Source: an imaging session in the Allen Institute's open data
# A motor cortex neuron that fires during drinking, asked to earn the drink

Two neurons in the upper layers of a mouse's motor cortex took turns controlling a water spout. Each turned out to have its own place in the act of drinking. One became active as the tongue first reached the spout, whether or not water followed. The other fired while the mouse drank, even when it had done nothing to earn the water. Both also fired at many other times.

The mouse showed no sign of learning to drive either cell. Its success still swung from one trial in ten to seven in nine, and later to none in more than fifty. Those swings owed much to how close the controlling cell's resting glow lay to the threshold for moving the spout, and little to how often it fired. The session shows how neighbouring neurons divide up a drink, and what a circuit does when reward is only loosely tied to its activity.

## The circuit and the task

Layer 2/3 of primary motor cortex combines sensory input with signals from other cortical areas and feeds the deeper neurons that send commands out of the cortex. It also responds to reward (eLife 2022, PMC8856656). A brain–computer interface tests how flexible this layer is, by making one chosen neuron the cause of reward. In published work with this task, mice learned within minutes. The chosen neuron's activity roughly doubled by the fortieth trial, and it rose more than that of surrounding cells (bioRxiv preprint 2026, PMC12991118).

Here, 18 hand-picked cells were imaged about 19 times a second, 125 micrometres deep, in a head-fixed male mouse aged 100 days. Its cortical neurons carried the red calcium indicator jRGECO1a, which brightens when a cell fires. A virus had also been injected to label cholinergic axons with a green indicator. The traces are taken to be cortical cell bodies, because they were sparse and nearly independent, whereas cholinergic axons share a broad arousal signal (eLife 2023, PMC10238096). Acetylcholine itself was not measured, and the mouse's earlier training is unknown.

Each trial began with a sound. Whenever the controlling cell's brightness passed a fixed threshold, the spout could step 0.7 mm closer, and brighter signals made it step faster. Nine steps within ten seconds made water available at the next lick. Steps followed the cell's signal by about 0.4 seconds, a delay that held throughout the session. Licks were recorded only when they touched the spout, so any made at a distant spout went unseen.

One neuron, called here the drinking cell, had control for 10 trials. A second, the first-lick cell, took over for 9. The drinking cell then resumed, with a slightly lower threshold, for a main block of 149 trials lasting 29 minutes. The other 16 cells are called the neighbours.

In all, the mouse got 22 rewards, each drunk with about 15 licks over two to three seconds. It also made 19 bouts of dry licking, at a spout that was close but had not arrived. Activity is given below as a percentage above a cell's resting brightness, and a burst means a calcium rise that stood clear of the noise. Weaker firing would have been missed.

## One cell fires during drinking, whichever cell earned the water

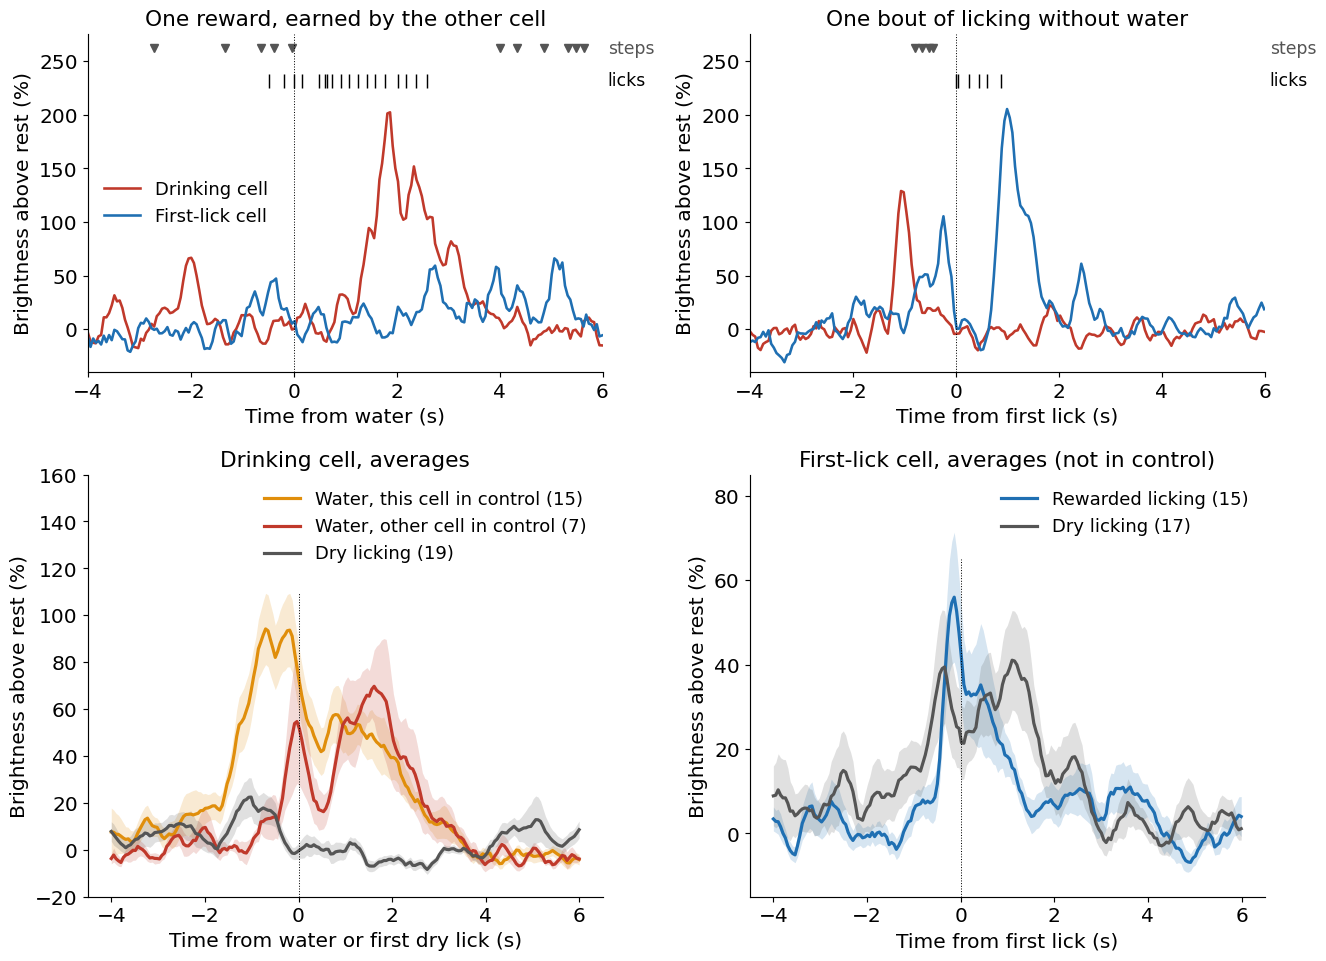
*Top: two selected examples. Bottom: averages with standard errors, with the number of events in brackets.*

While it controlled the spout, the drinking cell was bound to be active before reward. It averaged 53% above rest from two seconds to half a second before the water. But it also kept going afterwards, when firing could earn nothing. From half a second to three seconds after water it averaged 38%, against 4% at randomly shifted times. This was more than an afterglow. Bursts in these cells faded by half in about 0.3 seconds, and fresh ones appeared during 13 of the session's 22 drinks.

The handover to the other cell separated the two kinds of activity. The drinking cell's early rise disappeared, falling to 5%, although on two of the seven rewards it burst just as the spout arrived. Its drinking response stayed, at 43% against a chance level of 9% (p < 0.001), and ranged from 14% to 82% across the seven. So the early rise is what the task selects for, while the rise during drinking belongs to the cell.

That response did not wear off. It averaged 27% over the first seven rewards of the main block and 48% over the last seven, a difference within chance. Movement of the brain is an unlikely explanation, though it was measured only once a second. The tissue shifted sideways by about a micrometre in both wet and dry licking, and allowing for motion left the handover response at 41%. Removing the signal shared by all cells left 42%.

Dry licking did not excite the cell, which sat 4% below rest afterwards. That comparison is partly circular, since a burst would often have completed the trial and made the bout a rewarded one. But the cell was just as quiet in the six dry bouts during which it could not move the spout.

The likely source is input related to consumption, such as the feel of water, swallowing or sustained rhythmic licking. These cannot be separated here, because dry bouts were short, typically two or three licks. Nor was the cell devoted to drinking: 107 of its 149 bursts in the main block came well away from any recorded lick.

## The other cell marks the attempt

The first-lick cell became active whether or not water followed. In the blocks where it had no control, it rose to 39% in the second around the first lick of a rewarded bout, and to 29% for a dry bout. Both were far above the chance level of 4%, and they did not differ reliably from each other.

Its average signal peaked 0.2 to 0.4 seconds before the tongue touched the spout. That lead is about the size of the timing uncertainty, so it is safest to say that the cell fires at or just before contact. It then subsided while the mouse drank, averaging 11% even though licking was at its most vigorous. After dry licks it stayed higher, at 23%, with a second peak about a second after contact. Of its 34 largest bursts, 11 fell within a second of a lick, in periods that made up only 6% of the time. Still, four in five of its bursts in the main block came far from any recorded lick.

A cell that followed every tongue movement would have stayed active through drinking. This one looks more like a cell for starting or renewing a reach, or for an accompanying movement of the jaw, whiskers or forelimb. It also rose slightly, to about 7%, around jolts of the brain away from licking, which probably mark movements of the mouse. It could also be sensing a very close spout. No video was available to decide.

On average, then, the two cells cover successive parts of one action. Away from licking they had almost nothing in common, with a correlation of 0.05.

## The neighbours rise for water and dip with movement

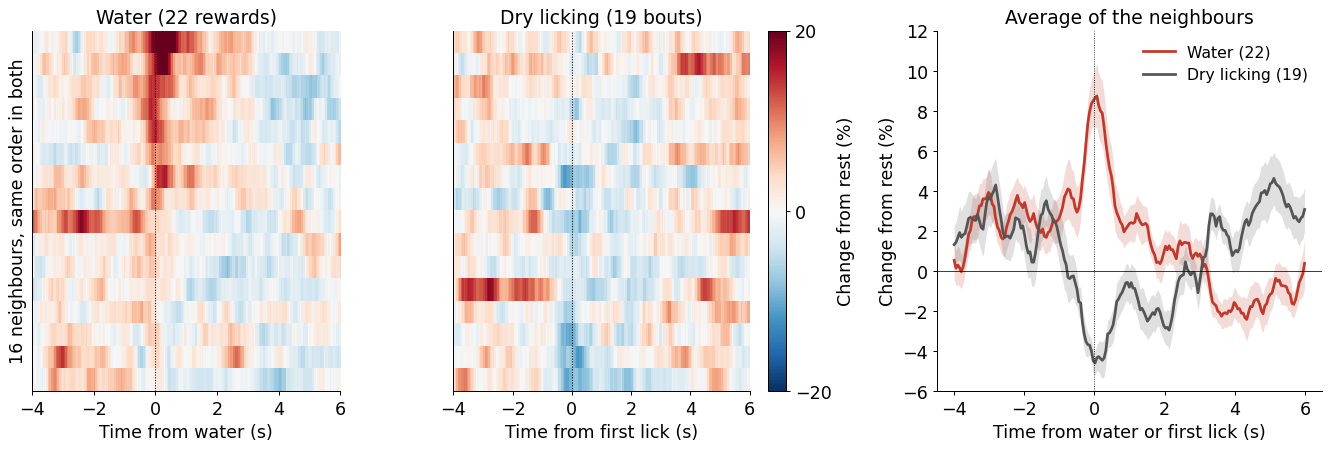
*Each row of the colour maps is one neighbour, sorted by its response to water.*

In the second around water delivery, the neighbours rose on average to 6.7% above rest, against a usual 1.4%. Six of the 16 rose reliably on their own, by 8% to 19%. Four of those stood out from the signal shared across the field, which includes light from surrounding axons and dendrites. The neighbours' preferences were stable: the pattern across cells in the first eleven rewards matched that in the last eleven, with a correlation of 0.77. The group's rise was over within about a second. It was followed, 3.5 to 5.5 seconds after the water, by a lull 1.6% below rest as the next trial began.

Around dry licks the neighbours fell to 3.6% below rest, and seven of them fell reliably. Measured from the first lick in both cases, all 16 were brighter in rewarded bouts than in dry ones. Given one bout of each kind, the group average was higher for the rewarded one 92% of the time.

It is tempting to read this as a signal of success and failure, but the timing argues against so simple a reading. The two kinds of bout already differed about half a second before the tongue made contact, when no water had been tasted. Rewarded bouts usually followed a quick run of steps, so the cells may have been responding to the spout's approach or to the mouse's expectation. The handover block supports a link to arrival. There the mouse began licking early, and the neighbours did not rise with those first licks (−0.4%). They rose when the spout arrived and gave water (4.0%).

Nor was the dip peculiar to dry licks. Around 64 jolts of the brain far from any recorded lick, the neighbours fell 3 percentage points below their usual level, compared with 5 for dry licks. Largely the same cells dipped in both cases (correlation 0.76). Allowing for brain motion removed about half of the dry-lick dip, though none of the rise at water.

The dip therefore seems to go with movement, which could either damp the cells or simply shift them out of focus. The rise is more likely to be neural, and one guess is that the spout's arrival brings a brief, widespread excitation. Cholinergic input could supply it, but this recording does not test that.

## Between drinks, the cells barely follow the task

The circuit was quiet for most of the session. Cells produced between 1.2 and 5.3 detectable bursts a minute, with a median of 2.2. The two controlling cells were among the three busiest, at 5.2 each. Away from licking, the typical pair of cells had a correlation of 0.06 and no pair exceeded 0.23, so no cell appears to have been counted twice.

The drinking cell's bursts were mostly private. When it burst away from licking, it rose 35 percentage points above its usual level while the neighbours rose by 2. Four of them joined in weakly, by about 5 points each. Its spontaneous firing probably reflects a particular set of inputs more than a general wave of arousal.

Across all trials of the main block, none of the 18 cells responded reliably to the starting sound. None responded to 159 isolated steps of the spout that occurred while the controlling cell was quiet. This matters for learning, since a cell already driven by the cue or by spout movement would give the mouse something to build on. In published sessions many neurons do respond to the cue, and experimenters deliberately choose a target that does not. The silence here may partly reflect such choices.

One change was locked to the trial. After a miss, all 16 neighbours dimmed, by 2.2% on average, from about the moment time ran out until just after the next sound. Their bursts became about a quarter rarer, though dimming alone would hide some, and the two controlling cells did not measurably dim. The published protocol gives the mouse no signal when time runs out, and the dimming was already present in the earliest trials. It could be a real lull or a change in stray light from the apparatus.

## The better controller was simply the brighter cell

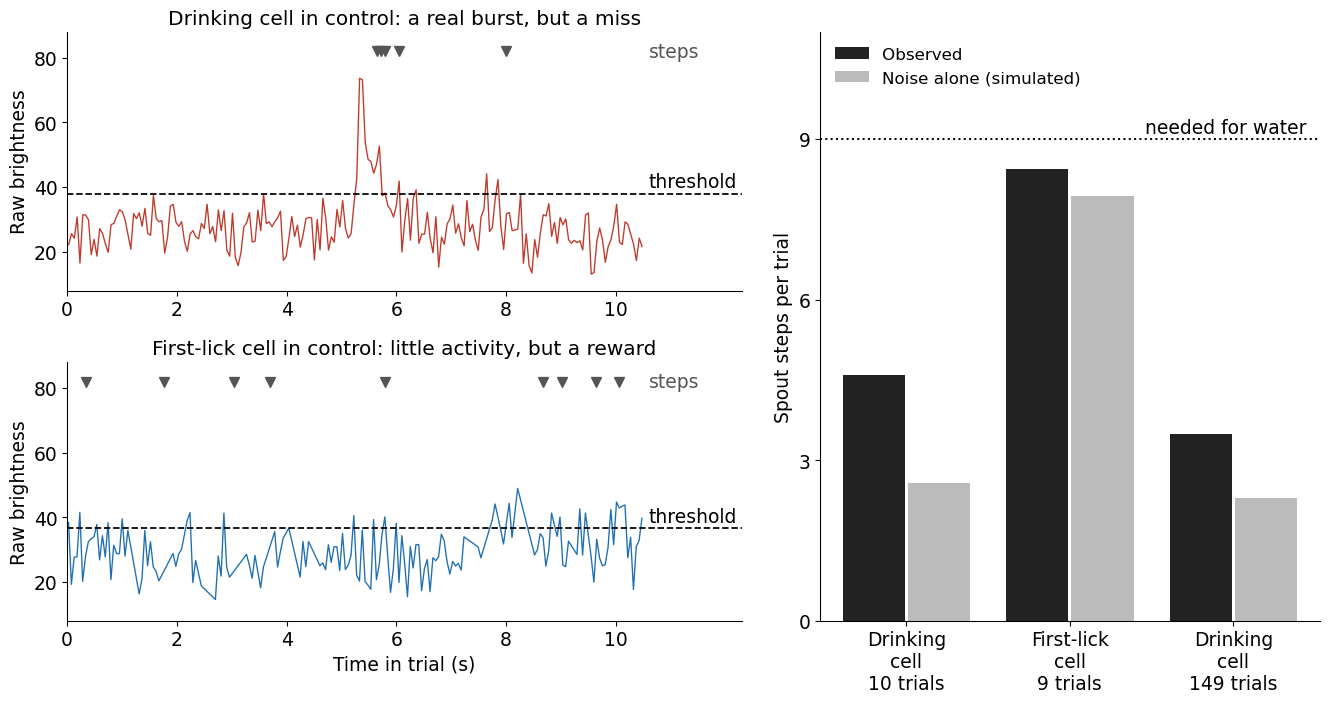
*Left: one trial under each cell's control. Right: observed steps, and the steps produced by each cell's quiet-time noise alone.*

When the first-lick cell took over, success jumped from 1 of 10 trials to 7 of 9. The cell had not become more active. It produced 9.9 bursts a minute before it had control and 9.2 while it had it.

What differed was its distance from the threshold. The two cells were given nearly the same threshold, but the first-lick cell was brighter at rest. It needed to rise by only 23% to move the spout, where the drinking cell needed 42%. These signals were dim, and they flickered by about 21% from one frame to the next. For the brighter cell, ordinary flicker was enough.

Replaying the recorded brightness through a model of the spout shows how much this mattered. The model, tuned on these trials, reproduced the outcome of 163 of the 168. Fed only quiet-time noise from the first-lick cell, it made 7.9 steps a trial, against 8.4 observed, and won about four of the nine trials. Fed that cell's activity from before it had control, it won nine of ten. Given the drinking cell's harder threshold, the first-lick cell's successful block would have yielded a single reward.

The drinking cell had to work for its water. Noise alone gave it 2.3 steps a trial in the main block, against 3.5 observed, but almost never a reward. Ten of its 14 rewards came within three seconds of a burst that at least doubled its brightness. So the spout made many small movements that said little about the neuron, and only occasionally a rapid approach that the neuron had really caused.

## The cell kept firing while reward slipped out of reach

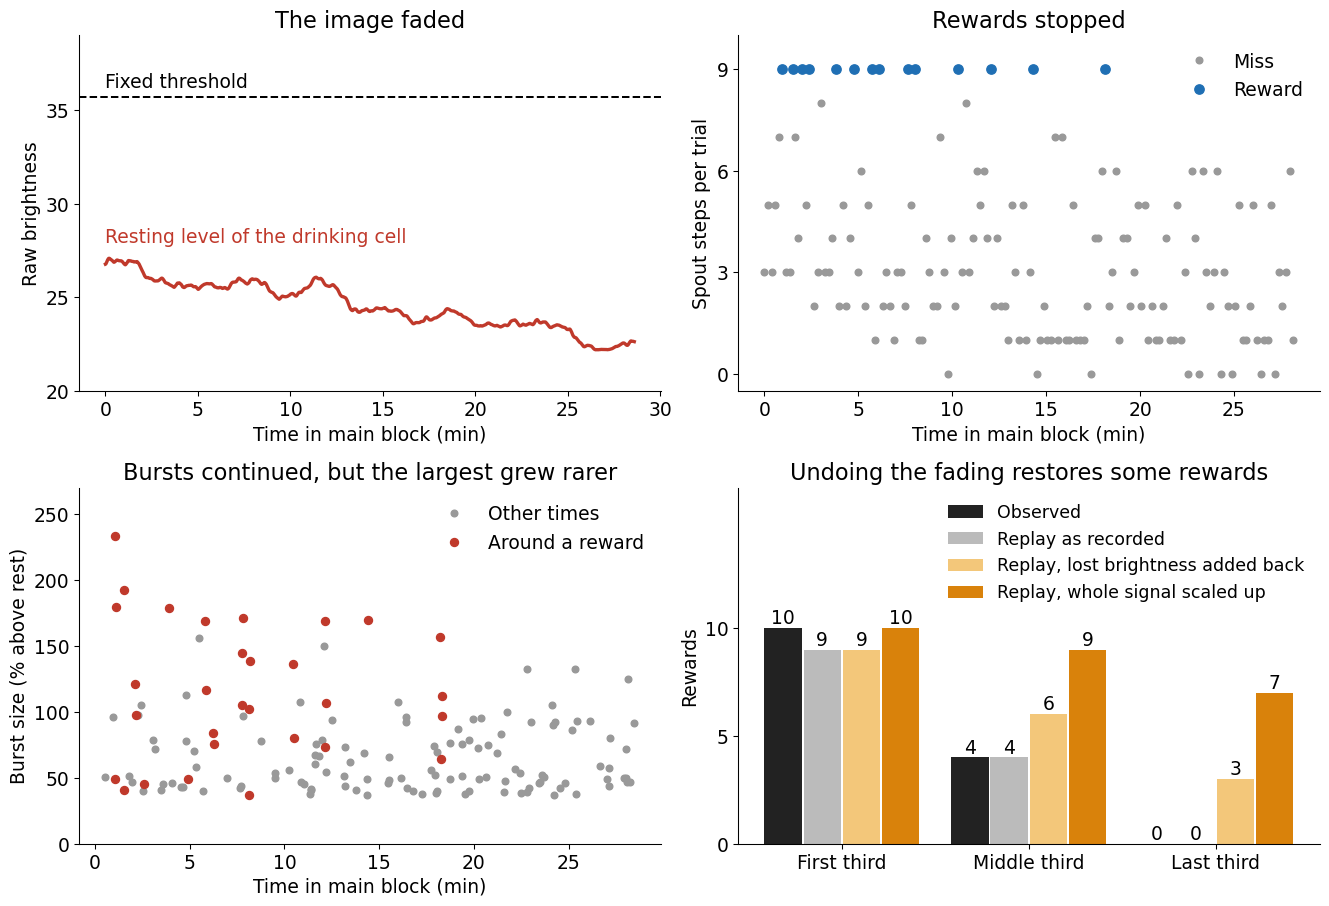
*The main block. Brightness fell against a fixed threshold, and rewards ceased although bursts continued. Bottom right: replays with the fading undone in two ways.*

The drinking cell earned 10 rewards in the first third of the main block, 4 in the second and none in the last. The final reward came on trial 96, after 18 minutes. The spout's average progress fell from 4.6 steps a trial to 2.5.

This looks like a mouse giving up, yet the cell produced 49, 50 and 50 bursts in the three thirds. Its average activity during trials showed no trend. There was no early learning either, with four rewards in the first twenty trials and four in the next twenty.

Meanwhile the whole image was fading. Every cell dimmed, by 13% to 25%, and the drinking cell by 15%. The focal depth ended within a micrometre of where it began, so bleaching of the indicator or a gradual loss of light is the probable cause. The threshold stayed fixed. A rise of 34% was enough to move the spout at the start, but by the end it took 58%.

With the lost brightness added back, a replay of the same activity earns 9, 6 and 3 rewards in the three thirds. Scaling the whole signal up, which also magnifies its noise, gives 10, 9 and 7. Either way rewards continue, but they still thin out.

So fading may not be the whole story. The cell's largest bursts, those that doubled its brightness, fell from 15 to 9 to 5, while the other 17 cells kept theirs (83, 67 and 76 in total). That contrast is only suggestive (p = 0.06), and part of it follows from the loss of rewards: leaving out bursts during drinking, the counts were 10, 7 and 5. A decline in the mouse's effort cannot be excluded.

## What this suggests about learning

In this one mouse, two layer 2/3 neurons had clear and different relations to drinking, and each showed its preference when it had no control over the spout. Neither became more active for being made the cause of reward. The evidence rests on 22 rewards and 18 selected cells, and the first-lick cell's nine trials were too few to test learning. Running and pupil size were not recorded.

Why the drinking cell was not reinforced remains a guess. Learning by reward presumably requires that the inputs which caused a burst be strengthened when water follows. Here water followed on fewer than one trial in ten, and the same burst bought less with each passing minute. The threshold was also stricter than in the published protocol, which sets it at the cell's median brightness. And because the cell fired during drinking anyway, any strengthening might have gone to inputs that act after the water arrives, which cannot bring the spout closer. A threshold that tracked resting brightness, together with occasional free water, would help tell these explanations apart.

